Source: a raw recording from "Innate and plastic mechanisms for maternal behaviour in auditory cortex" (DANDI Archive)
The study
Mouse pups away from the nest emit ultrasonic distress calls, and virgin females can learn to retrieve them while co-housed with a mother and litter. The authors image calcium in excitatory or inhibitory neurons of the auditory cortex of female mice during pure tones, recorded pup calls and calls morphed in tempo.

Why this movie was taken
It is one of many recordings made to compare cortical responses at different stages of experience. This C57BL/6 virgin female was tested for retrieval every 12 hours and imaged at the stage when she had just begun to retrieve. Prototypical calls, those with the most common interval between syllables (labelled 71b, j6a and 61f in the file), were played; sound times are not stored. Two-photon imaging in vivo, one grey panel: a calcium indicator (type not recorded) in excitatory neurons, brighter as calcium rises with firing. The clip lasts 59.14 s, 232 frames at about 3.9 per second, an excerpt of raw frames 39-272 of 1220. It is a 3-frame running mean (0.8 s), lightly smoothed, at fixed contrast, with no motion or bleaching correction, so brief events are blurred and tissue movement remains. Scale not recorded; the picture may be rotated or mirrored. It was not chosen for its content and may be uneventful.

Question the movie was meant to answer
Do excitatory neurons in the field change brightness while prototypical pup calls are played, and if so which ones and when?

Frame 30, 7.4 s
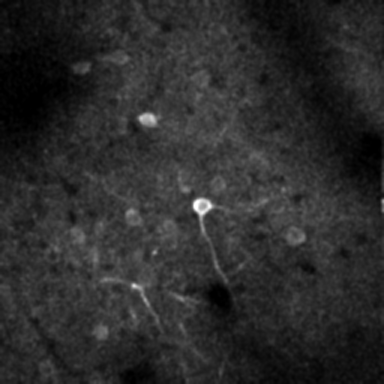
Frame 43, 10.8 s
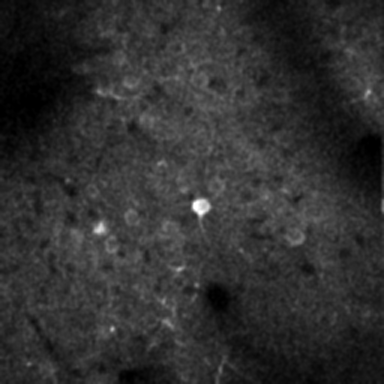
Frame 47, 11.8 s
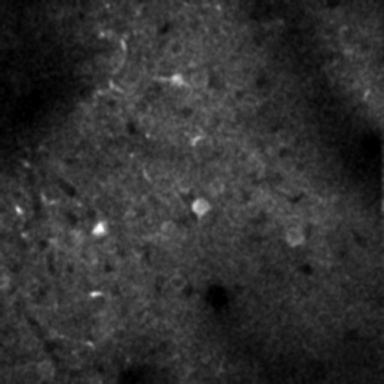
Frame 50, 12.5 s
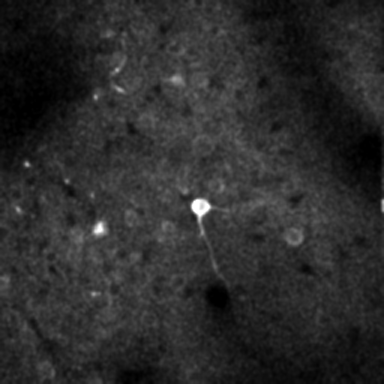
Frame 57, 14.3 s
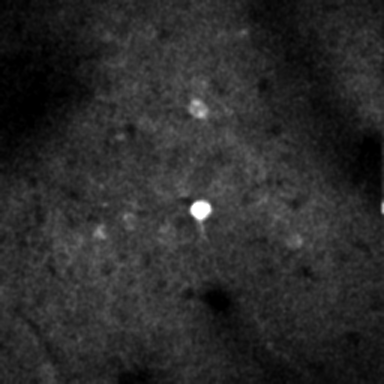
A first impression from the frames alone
Burst hysteresis in the soma: a bright rim with a dark nucleus on the rise, a filled disc on the decay. The same soma looks different on the way up and on the way down. The ring cell is a clear ring at 16.9-17.2 s, fills by 18.4 s and stays a disc at 20.2-24.6 s. It is a ring again at 26.9 s and a disc at 28.7-33.8 s. The central neuron is a ring at 7.4 s, filled at 10.0 s and a disc at 11.8 s, then regains a darker nucleus at its new burst (12.5 s) before filling again. The soma below the ring cell goes from ring (34.6 s) to filled (35.3 s). The display limit cannot explain the discs seen at moderate brightness, and falling load alone predicts a ring on the decay. Inference: some indicator is in the nucleus and reports nuclear calcium that lags the cytoplasm and clears more slowly. From other work, nuclear calcium in neurons often rises and decays more slowly than cytoplasmic calcium, and strong bursts can signal to transcription. Indicator entering the nucleus can also mark overexpressing cells with slow kinetics, which could partly explain the ring cell's long decays.

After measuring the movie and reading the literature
Calcium glow fills the cell's core late
In 77 of 105 active cell bodies measured in six movies of mouse auditory cortex, the dark centre of the cell was relatively fuller while a burst faded than while it rose, as expected if calcium in the nucleus follows calcium around it with a short delay, although no nuclear marker was there to prove it.

Three tests are missing and cannot be run here: a nuclear marker, a record of axial position, and unsmoothed raw frames with a known indicator. So the loop between core and rim is seen; nuclear calcium is inferred.

During a burst, calcium lights a neuron's cytoplasm as a ring round a dark centre; the centre then fills and stays filled as the burst fades. This holds in 3 of 3 named cells. At equal, unclipped rim brightness the centre/rim ratio is 0.69 rising and 1.20 falling in the central neuron, and 0.49 against 1.22 in the ring cell. The central neuron regains its dark centre at a second onset, 0.81 against 1.20 a second earlier, with 0.2 px of movement. The third cell moved about 4 px, so movement is not excluded there. The ring cell's late bursts loop only weakly.

Across six movies and four mice, 77 of 105 cells have a fuller core on decay; 28 do not. Only the main movie and mouse NV43 are significant alone. With one movie per mouse the count is 51 of 63, in other mice 33 of 41, and in still pairs 47 of 61. Small blobs, mostly processes, show no bias (39 of 87). Other somata in the same frames do not change (82 of 153 against 113 of 153 in the active cell), which speaks against movement of the tissue. A simulated cell without lag, passed through the averaging, clipping and gamma, gives 180 of 400, so the processing does not make the loop.

Time direction is only a majority result. A forward filter from edge to centre beats a reversed one in 104 of 162 events and loses in 44; by cell, 61 against 31 of 102. In NV43 even small blobs lean forward (19 of 29). The typical lag, 0.2 s, is shorter than a frame; 0.25-1.2 s applies to the three named cells.

Best reading, about 75%: indicator in the nucleus trails the cytoplasm. Slower indicator behaviour in the nucleus would look the same. Overexpression is not needed to explain the three cells but was not tested. No link to pup calls, retrieval or transcription was testable.

The source paper could not be read. The nearest known result, nuclear flux peaking at 0.6 s against 0.2 s in cytoplasm of cultured hippocampal neurons (PMC9795003), is the same kind of delay; uncaging work saw none (PMC1950097). What remains new is modest: the loop during ongoing bursts in vivo, and a caution that a nucleus/cytosol cut-off of 0.8 (PMC9699699), applied to one snapshot, could sort a cell either way.

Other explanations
1. Movement or change of optical section as main cause: about 10%. For: 2-4 px movement during the third cell's burst; a bystander's C/R varies (SD 0.22); no z record. Against: other somata in the same frames are unbiased (82/153); still pairs 47/61; central and ring cells loop within 0.4 px.
2. Slow spread from outer to deep cytoplasm, or indicator kinetics that differ by compartment without a nuclear calcium lag: about 10%. For: no nuclear marker. Against: a sharp, nucleus-shaped dark centre (inference). Different nuclear indicator kinetics would look the same as a calcium lag and is included in the favoured account as unresolved.
3. Averaging, smoothing, clipping or excerpting: about 2%. A simulated no-lag cell gives 180/400 up, median log change -0.005.
4. Mask bias: about 3%. Small blobs 39/87. Rim-half controls differ by as much as core/rim in single events (median |log| 0.11-0.25), and lean one way in main (25/37), NV39 same stage (21/32) and NV43 (16/22), so single events prove little.
5. Overexpressing, nucleus-filled sick cells as sole cause: unlikely. Not needed in the three cells, whose centres are dark at onset; not tested per cell.

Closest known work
Nearest: PMC9795003 (opened, passages read). Cultured hippocampal neurons, Fura-2, 30 Hz: nuclear calcium rises last; flux peaks at 0.6 s in the nucleus and 0.2 s in cytoplasm. Same: delay of tenths of a second. Differs: in vitro, evoked trains, nucleus identified as a region. What is left as new: only the rise/decay loop during ongoing bursts in vivo.
PMC1950097 (opened, passages read): uncaging in cultured hippocampal neurons, no measurable delay across the nuclear envelope. This goes against a barrier, though its transients last seconds and could hide a short lag.
PMC9699699 (opened, passages read): GCaMP in cortical nuclei in vivo; cells split at nucleus/cytosol 0.8. Same: nuclear indicator. Differs: a lasting property of the cell, not a within-burst change, in the passages read.
PMC3589694 (opened, passages read): RGECO in the nucleus, GCaMP3 excluded; no nuclear kinetics there.
PMC6664352 and PMC4397926 (opened): nothing relevant found.
PMC2718706 (abstract only): nuclear calcium and gene expression.

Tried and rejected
- A check detector and event-level counts replaced by cell counts. Event level: 125 of 167 soma events up (main 30/37, NV39 same stage 21/32, NV39 later 28/38, NV43 19/22, NV37 20/27, NV84 7/11); small blobs 58/125.
- Choosing events that are ring-like on the rise is biased by selection; not used. By mean ratio: 48/60, 46/57, 31/50 up, so the effect is weak (31/50) in bright-centred profiles.
- Lag fitted on the rim across movies: medians 0.10-0.20 s with controls 0-0.20 s; not usable. Refit from the edge with a time-reversed control: 104 forward, 44 reverse, 14 tie of 162; NV39 later movie nearly even by cell (9 vs 8 of 20).
- Single bystander soma too noisy; replaced by 153 bystander comparisons.
- A check syntax error.
- Pup-call timing: not testable.

